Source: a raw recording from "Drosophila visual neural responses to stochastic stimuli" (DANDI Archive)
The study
The authors image neurons of the motion-detection circuit in the optic lobe of living fruit flies during visual stimulation, and alter ion channel expression in single cell types to ask how the timing of excitatory and inhibitory inputs relates to the speed tuning of motion detection. Tm3 is one of the excitatory medulla inputs to the direction-selective T4 cells.

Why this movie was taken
It is one of many recordings in the collection, from a female control fly with no manipulation listed (Tm3_GC6f); other recordings have slowpoke or NaChBac expressed in Tm3. Tm3 neurons carry GCaMP6f, which brightens as calcium rises. Single panel, two-photon fluorescence (930 nm excitation), grey scale. The clip is an excerpt, 0 to 59.69 s, 195 frames, each averaging 4 raw frames (about 0.31 s), so faster changes are blurred. Timing assumes the stated 13 Hz; the series header says 3 Hz, taken to be an error. Light smoothing, one fixed contrast, enlarged 2x. Frames appear already motion-corrected, which can leave black margins or jumps; no bleaching correction. Scale and orientation are unknown. The stimulus shown during the clip is not stored; horizontal stripes or uniform background flicker are probably stray stimulus light. The clip was not chosen for its content and may be uneventful.

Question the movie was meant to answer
How does calcium in unmanipulated Tm3 neurons vary over time during a visual stimulus session, if it does, and where in the field?

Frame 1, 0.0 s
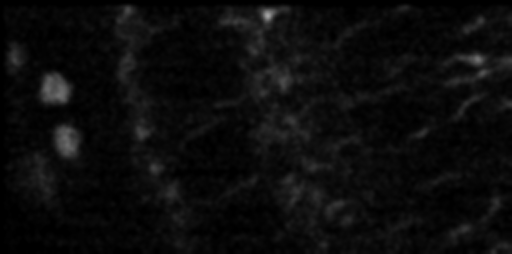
Tm3 neurons are columnar cells of the fly medulla, repeated across the visual map. Each has a cell body at the medulla's outer edge, a process that runs inward through the layers with arbors at several depths, and an axon that continues to the lobula. From other work, light hyperpolarizes L1, whose glutamate normally inhibits Tm3. A brightening spot therefore helps release Tm3, which depolarizes and takes calcium into its arbors. L1 is not the only route: GABA receptors contribute, and Tm3 still responds after losing its own glutamate-gated channel GluClα (PMC6845231). Its cholinergic terminals in the deepest medulla layers (M9-M10) then excite T4 dendrites, where input timing helps set speed tuning. With no manipulation listed here, GCaMP6f reports the native Tm3 calcium against which the slowpoke and NaChBac flies can be compared.

The architecture is already readable: two compact, rounded profiles are probably somata, a narrow arbor band lies beside them, and a broader, patchy band lies further in, linked by thin neurites. Brighter processes on the far side may be axons or deeper neurites. Without a known orientation, I would not assign layer numbers yet.

Baseline calcium looks low and uneven in the arbors, with a few brighter varicosities. The somata's stronger signal probably reflects more indicator in a large volume, rather than greater activity. One frame cannot separate resting fluorescence from a response.

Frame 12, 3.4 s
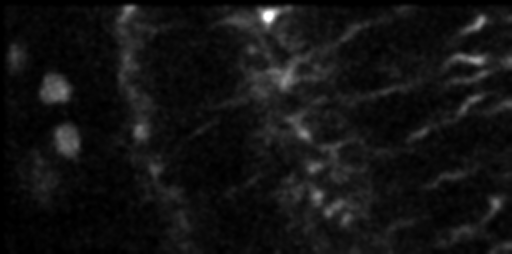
Tm3 neurons undergo a calcium rise, concentrated in the arbors of the broad inner band. After nearly three seconds of weak wavering, slight brightening at 2.8 s becomes, by 3.4 s, a distinct rise in varicosities and short branches along the band, with nearby neurites and several far processes also brighter. Cells in several columns rise within about 0.6 s, with no resolvable sweep, which suggests shared drive, perhaps a brightness increase that relieves L1 inhibition and opens voltage-gated calcium channels. Without the stimulus record, that remains a guess.

The outer arbor band changes much less, and the somata hardly at all. Calcium probably enters mainly at synaptic varicosities and stays largely local, while the somata sit at the end of thin neurites. This supports reading their earlier brightness as indicator load.

A small focus shift could also sharpen branches, but the steady somata and the faint earlier presence of several of these sites favour calcium.

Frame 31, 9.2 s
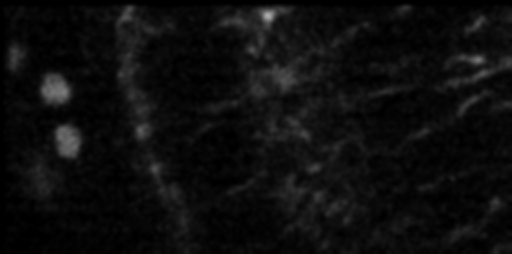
Tm3 neurons hold calcium high for between four and five seconds and then clear it quickly. Arbors of the inner band fluctuate without declining until 7.7 s, lose most of the raised signal between 8.0 and 8.6 s and are close to their dim starting state by 9.2 s. In other recordings Tm3 answers a steady brightness step only transiently (PMC6845231), so a plateau this long probably needs repeated drive, for example a moving or flickering pattern that keeps renewing calcium entry. The steep fall is about as quick as GCaMP6f decay usually is, which suggests that entry stopped abruptly and that pumps and exchangers removed the rest. The stimulus record that could show why is missing.

Varicosities in several columns, their connecting neurites and the far processes fade over the same period, which again suggests shared drive. The outer band also takes part, building slowly to its brightest near 7.7 s.

The two main somata respond as well, but on a slower course. They climb gradually to about a third above their starting level by 7.4-7.7 s and are still clearly raised at 9.2 s, when the arbors have nearly cleared. Calcium probably reaches the cell body late, along its thin neurite or through weaker local entry, and leaves its larger volume slowly.

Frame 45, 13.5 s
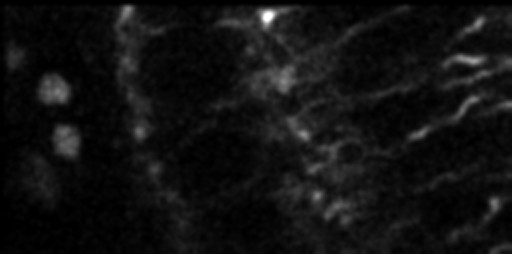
Tm3 neurons enter a second calcium rise after several seconds near baseline. Their arbors waver weakly, with a small bump near 10 s, reach their dimmest around 11.1-11.4 s, then brighten clearly from 13.2 s. Varicosities and short branches of the inner band lead in strength, the far processes rise with them, and the outer band changes less, as in the first response. This begins roughly ten seconds after the first, which could mean a repeated stimulus, but two events cannot establish a rhythm. Recovery to a low level followed by another rise shows that the first decline was not bleaching or lasting loss of responsiveness.

The somata finish clearing their calcium only now. Still raised at 9.2 s, they drain to their resting level by about 11.4-12 s, roughly three seconds after the arbors fell, and have barely begun to brighten again at 13.5 s. Such a lag fits a large cell body that fills and empties slowly at the end of a thin neurite.

A thin neurite between the bands fades as other branches sharpen, so a small focus change may contribute to the crispness. Widespread brightening across columns still favours calcium entry.

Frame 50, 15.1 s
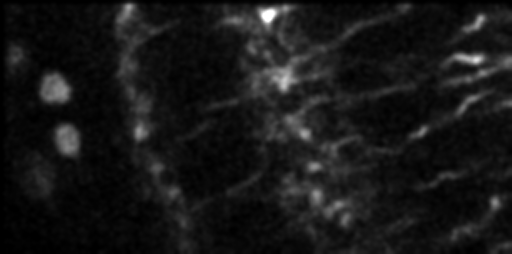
Tm3 neurons sustain and deepen the second calcium rise. The level holds through 13.8 s, then climbs by 14.5-15.1 s in the main varicose cluster of the inner band, in varicosities at one end of the band and in the outer band, while the cluster's nearest neighbours gain less. Some far processes brighten further and others, already bright, hold level. Still rising nearly two seconds after onset, calcium entry is probably outpacing pumps and exchangers, as in the first plateau. The unequal gain could reflect local differences in synaptic drive or calcium-channel density, though the optical section through each arbor also matters.

The somata brighten too, by roughly a quarter to a third since 13.5 s. They were scarcely raised when the arbors first rose, so this is a delayed gain, as in the first response, and probably reflects calcium arriving slowly in the cell bodies.

The thin neurites crossing between the bands also become easier to trace. This fits calcium reaching the connecting processes, though a curved branch in the inner band changes its outline as they appear, so a small focus change may contribute. I would not read it as a signal travelling between layers.

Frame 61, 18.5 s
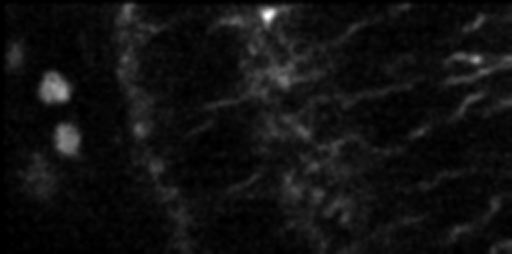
Tm3 neurons end their second response: calcium stays high for nearly five seconds, then falls sharply. The main arbor cluster of the inner band strengthens to its peak around 16.6-17.2 s, eases by 17.8 s and loses most of its signal by 18.5 s. Neighbouring varicosities, the outer band and the far processes dim with it. A fall this quick fits GCaMP6f decay once calcium entry stops, perhaps because the visual drive ends. Similar durations in the two responses make a repeated stimulus more plausible, though not proven.

The somata again follow late. They keep brightening until about 17.5 s, well over half above rest in the brighter one, and have given up little of that at 18.5 s. A general loss of focus or bleaching would have dimmed them with the arbors.

The columns do not follow identical courses. Varicosities at one end of the inner band drop by about a third between 15.1 and 16.0 s while the main cluster is still gaining, perhaps reflecting local visual input or slight focus differences. The outer band, weak in the first response, takes a strong part here: it peaks at 17.2 s, with one varicosity about three times its resting brightness.

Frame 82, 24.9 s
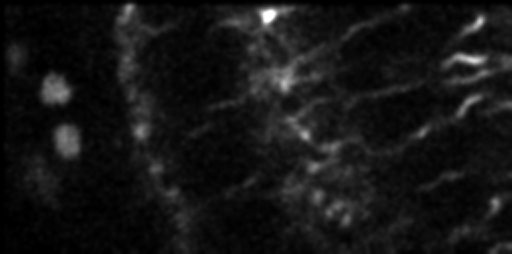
Tm3 neurons finish clearing their second response, then begin a third. The arbors lose nearly all the remaining signal by 19.4 s and then waver close to their floor, lowest near 21.5-22.2 s. The somata clear far more slowly: at 20.0 s they are still well raised, and they reach rest only around 21.8-22.5 s. Arbors, with their thin branches, probably empty quickly through pumps and exchangers, while the larger cell bodies take seconds longer.

By 24.0 s calcium has risen strongly in the inner band's main cluster, neighbouring varicosities and far processes, and it remains high at 24.9 s. Three rises now start about ten seconds apart, making a periodic stimulus considerably more likely.

The outer band takes a clear and early part this time. Its varicosities nearly double at 22.8 s, when the inner band has only begun to recover, and then settle back slightly as the inner band and far processes gain. This might reflect earlier input to the outer arbors, but slight focus changes could contribute, and one such lead does not establish a sequence between layers. The somata begin a slow rise behind the arbors, visible by 24.9 s.

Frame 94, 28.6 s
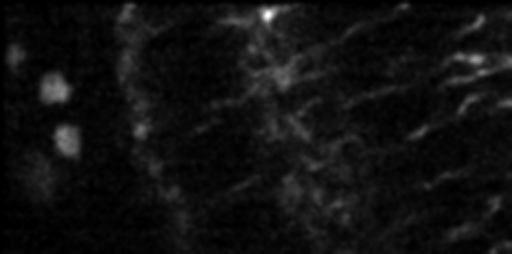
Tm3 neurons hold their third calcium response until 28.0 s, then drop out of it abruptly. After a brief dip across the arbors at 25.8 s, the main cluster of the inner band deepens to a peak around 26.8-27.4 s and is still high at 28.0 s, but it loses much of its signal by 28.3-28.6 s. This sharp fall comes about ten seconds after the previous one. Starts and ends now both recur at that spacing, so a periodic stimulus looks likely, with calcium entry probably stopping when the drive ends and GCaMP6f then decaying.

Varicosities at one end of the inner band share the dip and then gain with the main cluster until 27.7 s. They therefore do not repeat the early weakening of the second response, which makes a fixed difference between these columns less secure.

The outer band builds late, its brightest varicosity peaking near 27.7 s, and dims with the inner band. The far processes lose a similar share of their raised signal; they look brighter afterward mainly because they rest brighter. The two main somata climb to a late peak around 27.4-28.0 s and lag the arbors in falling, again a slower somatic course.

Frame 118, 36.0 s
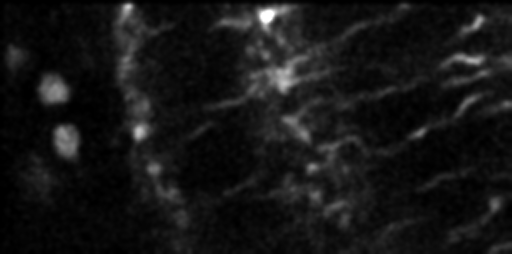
Tm3 neurons repeat the cycle: the arbors are close to their floor by 28.9 s and stay there until a fourth response begins near 32.9 s, which is strong by 33.5 s and again at 36.0 s. Four rises about ten seconds apart make a periodic visual drive the leading explanation. The somata once more empty late, reaching rest only near 31 s, and are rising again by 36.0 s. The return to full strength shows little sign of bleaching or fatigue.

Within the inner band, varicosities at one end brighten strongly by 33.5 s, weaken until 35.4 s and begin to recover, while the main cluster builds to 34.8 s, sags briefly and is stronger still at 36.0 s. As in the second response, these columns divide the response differently, perhaps through transient versus sustained local input, although the third response lacked this pattern and sampled depth could contribute. The far processes are also near their brightest at 33.2-33.5 s and ease afterward.

The outer band is still dim at 32.3 s and brightens with the inner band, so its earlier lead at 22.8 s did not recur here. It gains mostly later, and its varicosities are clearest at 36.0 s.

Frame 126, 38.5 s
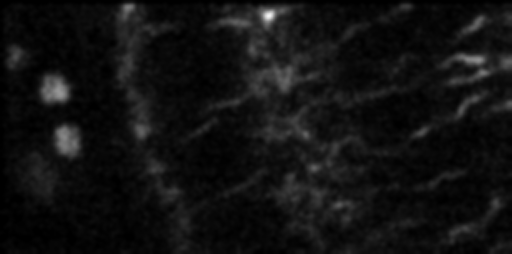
Tm3 neurons end their fourth response: calcium stays high until about 37.5 s, then falls steeply by 38.2 s and further by 38.5 s. This is the fourth sharp fall at about ten-second spacing, each after a plateau of nearly five seconds, so a stimulus that switches on and off probably sets both edges. When the drive stops, voltage-gated calcium channels could close throughout the arbors, leaving GCaMP6f to decay as pumps clear the remaining calcium.

During the plateau the main cluster barely changes, while a varicosity on the adjacent branch gains and is strongest at 37.2-37.5 s. The varicosities at the far end of the band, which had weakened, also recover by 36.9-37.5 s. Locally different drive or calcium handling is again suggested. Inner band, outer band and far processes then dim together, with no resolvable order and a similar loss of their raised signal.

The two main somata gain about a tenth to a quarter more by 37.5 s, peaking with the end of the plateau, and at 38.5 s still hold more than half of their rise. The edge soma is also at its brightest near 37 s. Cell bodies therefore take part in each response, but fill and empty more slowly than arbors.

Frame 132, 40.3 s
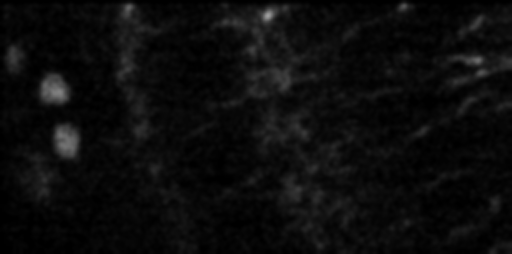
Tm3 neurons have emptied most of their arbor calcium, and the cell bodies now carry the slow part of the fourth recovery. The main cluster of the inner band is already close to rest by 39.1 s, then flickers slightly and is faint at 40.3 s. The neighbouring varicosities, the connecting neurites, the outer band and the far processes follow the same course, again without a resolvable order.

The two main somata drain steadily over the same interval, losing roughly a tenth to a seventh of their brightness, and are still above rest at 40.3 s. This repeats the earlier recoveries: arbors clear within about a second of the fall, probably as GCaMP6f releases its calcium once entry stops, whereas somata take about three seconds longer. A larger volume for each unit of membrane, and slow exchange through a thin neurite, could explain the difference, though weaker extrusion in the cell body is also possible.

The far processes dim as early as the inner arbors, so nothing here suggests that they clear later. The staggered timing between arbors and somata argues against bleaching or a single focus loss, though a thin neurite's visibility still varies between frames.

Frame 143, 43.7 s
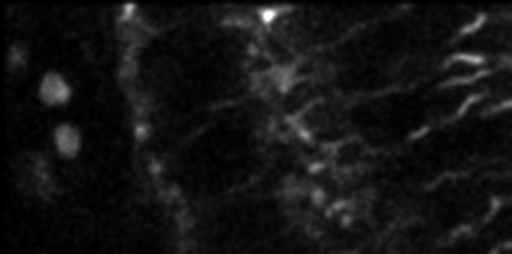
Tm3 neurons reach their lowest calcium between 40.6 and 41.8 s and then begin a fifth response, again about ten seconds after the last, so a repeating visual drive remains the best explanation. The arbors only waver until 42.8 s, rise modestly by 43.1 s and steepen by 43.4-43.7 s, when varicosities and short branches across several columns of the inner band stand out together. Inhibition has probably lifted, letting calcium channels open in many arbors at once.

The far processes flicker slightly at 42.2-42.8 s but rise clearly only with the inner band, so no earlier entry there can be claimed. The outer band gains modestly, mainly in its varicosities.

The somata are still draining when this interval opens. They reach rest by about 41.8-42.8 s, roughly a second before the arbors turn upward, and then begin to brighten by 43.7 s. Each response thus starts with almost no calcium left over in the cell body. The edge soma varies from frame to frame, so a small focus shift may add to the contrast of some branches.

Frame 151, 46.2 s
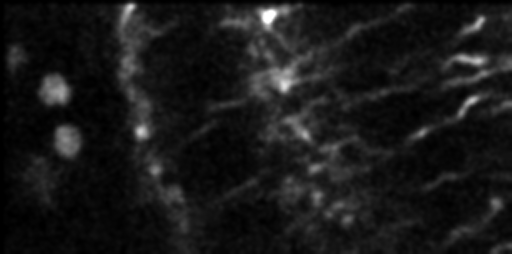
Tm3 neurons build their fifth calcium response in two stages. The main cluster of the inner band strengthens by 44.6 s, sags through 45.2-45.5 s and is strongest at 46.2 s. Dips about two seconds after onset also appeared at 25.8 s in the third response and 35.4 s in the fourth, so this one probably belongs to the response, perhaps a weaker moment in the stimulus or an onset transient that adapts before calcium entry builds again. Movement could still contribute.

Varicosities at one end of the inner band, prominent by 43.7-44.0 s, share the dip but recover only to about their early level, whereas the main cluster ends well above its own. These columns therefore seem to take more of their response early. The far processes are also near their early peak by 44.0 s, ease and return.

The outer band contributes mainly late: its brightest varicosity and the surrounding arbor are clearest at 46.2 s. The somata climb steadily with only a slight pause at the sag, gaining a quarter or so since 43.7 s, which fits slow filling of the cell body. Thin neurites between the bands become easier to trace from 44.6 s, which probably reflects calcium in the connecting processes.

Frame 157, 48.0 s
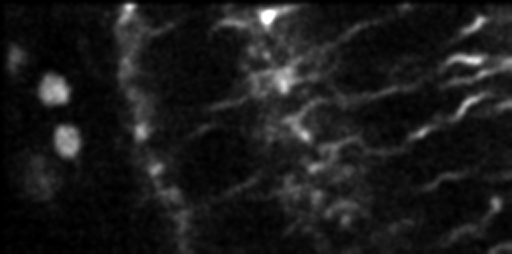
Tm3 neurons carry their fifth calcium plateau to its peak, the strongest response so far in the inner band's neighbouring branch, the far processes and the somata, and calcium entry is probably still matching or exceeding removal. The main cluster of the inner band and its neighbouring branch are brightest at 47.1-47.4 s and only slightly softer at 48.0 s. The earlier steep drops, near 8.3, 18.3, 28.4 and 38.3 s, predict the next within a few tenths of a second, so the drive has probably not yet switched off.

The outer band's brightest varicosity flickers, strongest at 46.8 s, and is weaker by 47.7-48.0 s, while the rest of that band holds until 47.4 s and declines only slightly. This may be an early decline in outer input, but it is small.

The somata gain about a quarter to a third over this interval and at 48.0 s stand near double their resting brightness. They peak after the arbors, as in earlier responses, so this is best read as calcium accumulating in the cell body during sustained drive rather than a focus change. Neurites joining the inner band to the far processes also become more continuous as their calcium rises.

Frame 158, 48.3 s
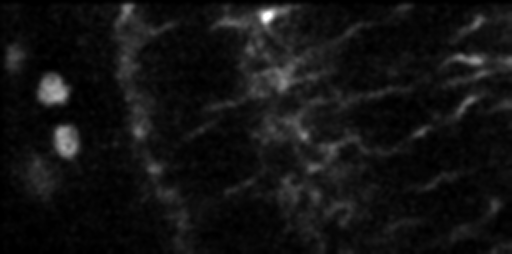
Tm3 neurons drop out of their fifth response: within a single 0.3 s frame, the main cluster of the inner band loses about 60% of its raised calcium signal, and the adjacent branch and its terminal varicosity dim with it. This is the fifth steep fall at about ten-second spacing and comes when the earlier ones predicted, so an externally timed visual drive is now strongly favoured. Renewed inhibition has probably hyperpolarized Tm3 and closed calcium channels, so that GCaMP6f decays as calcium is removed.

The outer band loses a similar share of its rise, and the far processes at least as much, although they still look bright because they rest brighter. The thin neurites between the bands lose less, about 40%, which might reflect slower clearance away from the varicosities, but their signal is weak.

The main somata give up only about a quarter of their rise in the same frame. Their brightness here is not a steady reference: it is calcium left from the plateau, leaving the cell body more slowly than the arbors. Arbors falling while somata stay high still argues against bleaching or a general loss of signal.

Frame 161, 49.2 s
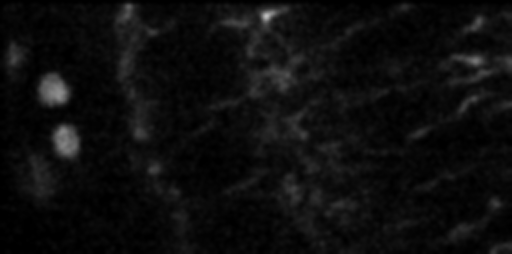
Tm3 neurons continue clearing calcium after the fifth response, quickly in the arbors and slowly in the cell bodies. The inner band's main cluster and the neighbouring branch lose most of their remaining signal by 48.6 s and are near rest by 48.9-49.2 s. Calcium entry has probably fallen sharply as inhibition returned, leaving pumps and exchangers to remove the remainder while GCaMP6f releases its calcium, and the arbors need only about a second.

The decline reaches beyond the varicosities: neurites leading from the inner band toward the far processes become faint, and the outer band falls to its floor. The far processes also approach rest by 49.2 s, on the same schedule as the inner band. One small varicosity beside the main cluster stays distinct until 48.9 s, but a slight focus change could explain that.

The thin neurites between the bands dim a little more gradually than the varicosities. The two main somata drain from their high peak but at 49.2 s are still roughly a third above rest, when nearly every arbor has emptied. This separation, repeated in each recovery, shows that the cell body keeps its own slower calcium time course.

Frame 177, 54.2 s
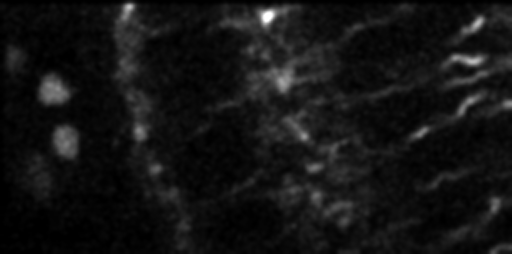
Tm3 neurons finish clearing calcium, reach their low near 51.4-51.7 s and then begin a sixth response. The arbors have little left to lose and waver near rest; it is the somata that drain through this interval, returning to baseline only around 51.4-52.0 s, some three seconds after the arbors fell. The inner band's main cluster is only slightly brighter at 52.6 s, distinct by 53.2 s and strong at 54.2 s, with varicosities in other columns rising alongside it. This again comes about ten seconds after the previous onset, so a periodic drive remains the best explanation. The gradual start may mean calcium channels begin opening before inhibition has fully lifted.

The far processes rise with the inner band, faintly at 52.6 s and clearly by 53.2 s, so neither compartment has a resolvable lead. They are brightest at 54.2 s, while the outer band gains modestly.

The two main somata brighten only slightly at first, about a sixth by 54.2 s, repeating their delayed entry into each response. The rise is widespread and shared across columns, so a focus shift is unlikely to have produced it.

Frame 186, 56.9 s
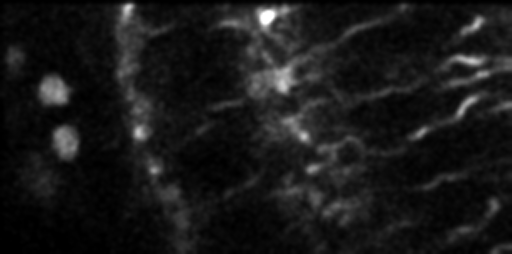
Tm3 neurons hold their sixth calcium response on a first, lower plateau and then deepen it late. The inner band's main cluster fluctuates around a steady level from 54.2 to 56.0 s, climbs through 56.3-56.6 s and is brightest at 56.9 s, with the neighbouring branch and its terminal varicosity following. The third to fifth responses also paused or dipped about two seconds after onset and then built up, so a two-stage course is probably real. Changes within the stimulus could produce it, or calcium entry may begin with a transient, adapt and build again.

Varicosities at one end of the band rise to about 55.1 s, ease and partly recover, ending near their early level while the main cluster ends well above its own. The outer band's two main varicosities gain strongly at 56.9 s, showing that the late stage is shared outside the inner band, and the far processes brighten again with them.

The somata rise slowly through the whole interval, by about a fifth since 54.2 s, and are brightest at the end. They integrate the response rather than following its fluctuations. Connecting neurites sharpen late, which fits calcium filling them, though a small focus shift may add contrast.

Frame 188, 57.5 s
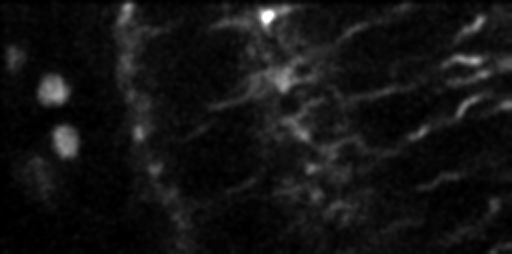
Tm3 neurons ease back from the late peak of their sixth response without yet showing a full switch-off. The main cluster of the inner band is still strong at 57.2 s, then drops by about a quarter at 57.5 s, together with the neighbouring branch's terminal varicosity and the diffuse arbor around both. The outer band's two main varicosities weaken as well, and so do the far processes, so the loss is shared across the arbors. The earlier steep falls predict the next near 58.2-58.5 s, so this loss is somewhat early; the drive may be weakening or calcium entry adapting before the response ends.

Movement is a serious alternative. A looped branch of the inner band opens into a forked shape, and a neurite running from the main cluster toward the outer band becomes continuous as the varicosities soften. A focus shift therefore probably explains part of the dimming, and the strength of the 56.9 s peak may also have depended partly on sampled depth. The two main somata, near their slow peak at 57.2 s, fall little and stay well above rest.

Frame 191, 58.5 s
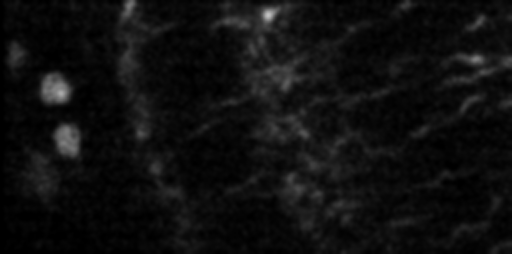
Tm3 neurons switch out of their sixth response at the time the earlier cycles predicted, but in two steps. Calcium in the inner band's main cluster stays at its reduced level at 57.8 s, slips further at 58.2 s and is near rest by 58.5 s, along with the neighbouring branch and its terminal varicosity. The level never regained its 56.9 s peak, so the easing at 57.5 s lasted; early adaptation or a weakening drive remains possible alongside a focus change. This is the sixth sharp fall at about ten-second spacing, best explained by an externally timed drive whose end lets inhibition return and stops calcium entry, leaving GCaMP6f to decay.

The far processes and the outer band fall over the same frames, close to their own resting levels. The one far process that stays fairly bright is also bright at rest, so it gives no sign of later clearance.

A group of varicosities farther along the inner band, slightly clearer at 58.2 s, stays visible with altered outlines, so a slight focus shift probably contributes locally. The main somata have lost only a small part of their rise, which repeats their slow recovery and argues against bleaching or general signal loss.

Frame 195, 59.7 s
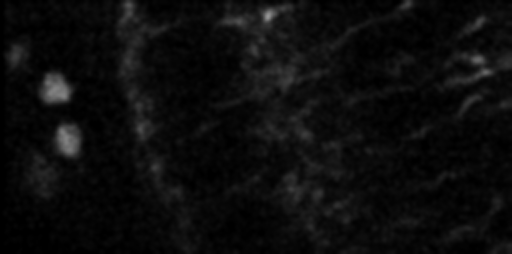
Tm3 neurons leave the arbors nearly empty of raised calcium while the cell bodies are still clearing the sixth response. The inner band's main cluster and neighbouring varicosities hover just above rest from 58.8 to 59.4 s and are faint at 59.7 s. Most calcium entry has probably stopped under renewed inhibition. The two main somata decline slowly and remain about a quarter above rest at the end; in earlier cycles they needed about three seconds after the fall to empty, so the clip ends before their recovery is complete.

The far processes are also near rest, and their slight dimming at 59.7 s is shared with the inner arbors. The outer band does not decline further and one varicosity is briefly clearer at 59.4 s, probably a small focus change.

Across the clip, native Tm3 calcium cycles every ten seconds, up for about five and down for about five, strongest in the inner arbors, shared across columns and with no obvious fatigue. The outer band builds more gradually, and the somata follow late and drain slowly. A periodic visual drive remains inferred.

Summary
Tm3 neurons carry brightness-increase signals through the medulla to T4. From other work, L1 glutamate inhibits them and a brightening spot relieves that inhibition, with GABA pathways also contributing (PMC6845231). Here, GCaMP6f shows Tm3 calcium cycling six times, ten seconds apart. Clear rises appear by about 3.4, 13.5, 23.4, 33.2, 43.7 and 53.2 s, and each lasts between four and a little over five seconds. Steep falls follow near 8.3, 18.3, 28.4, 38.3, 48.4 and 58.3 s. The arbors are back near rest about a second later.

Varicosities and branches of the inner arbor band respond most, the main cluster reaching roughly two to four times its resting brightness, with far processes, perhaps axons, rising alongside. The outer band builds more gradually and is weakest in the first response. The main somata also respond, by about 30-100%, but they peak late and take about three seconds longer than arbors to empty. There is no obvious fatigue or bleaching. The regular timing probably reflects a periodic visual drive, though no frame shows L1 or the stimulus.

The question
The movie largely answers it. Native Tm3 calcium varies in repeated plateaus, strongest in the inner arbor band across several columns. Frames at 3.7, 16.6-17.2, 26.8-27.4, 36.0, 47.4 and 56.9 s show high arbor calcium; 0.0, 11.4, 22.2, 31, 41.8 and 51.4 s show lows. The somata lag, as frames at 9.2, 20.0 and 49.2 s show. Three other control recordings, one from the same fly, cycle at the same ten seconds, and their rises fall within about a second and a half of the same phase when counted from the start of each recording. That strongly favours an external, timed stimulus over an internal rhythm. Its content, the response latency and layer identity remain unresolved. From other work, Tm3 answers a steady step only transiently (PMC6845231), so these long plateaus suggest a moving or flickering pattern. Small focus shifts affect fine branches. Ten seconds assumes 13 Hz; at 3 Hz the period would be about 43 s, but a round period fits 13 Hz better.

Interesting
1. The arbors divide each response differently. On average, varicosities at one end of the inner band and the far processes reach roughly 70-90% of their late level within half a second of onset, the main cluster about half and the outer band about a third; most responses then pause or dip near two seconds and build again. This could mean transient versus sustained input at different positions or layers. Confidence is moderate, because cycles vary and sampled depth may differ. Volumetric imaging with full-field and locally mapped stimuli would test it.

2. Arbor calcium falls with a time constant near 0.6-0.9 s, about as fast as the indicator allows, so calcium entry seems to stop abruptly. The fall is certain; its cause is not. Voltage and calcium imaging together would help. Losing GluClα in Tm3 alone may not be enough to test L1, since Tm3 still responds without it (PMC6845231); silencing L1, or blocking GluClα and the GABA receptor Rdl together, would be more telling.

3. The somata lag the arbors by about 0.6 s and decay with a time constant near three seconds, a course also seen in somata of the three other control recordings. Confidence in the lag is high. Diffusion along the thin neurite, weak local entry or slow extrusion from a larger volume could explain it. Imaging soma and arbor of single Tm3 cells at full frame rate, with tagged calcium channels, would separate these.

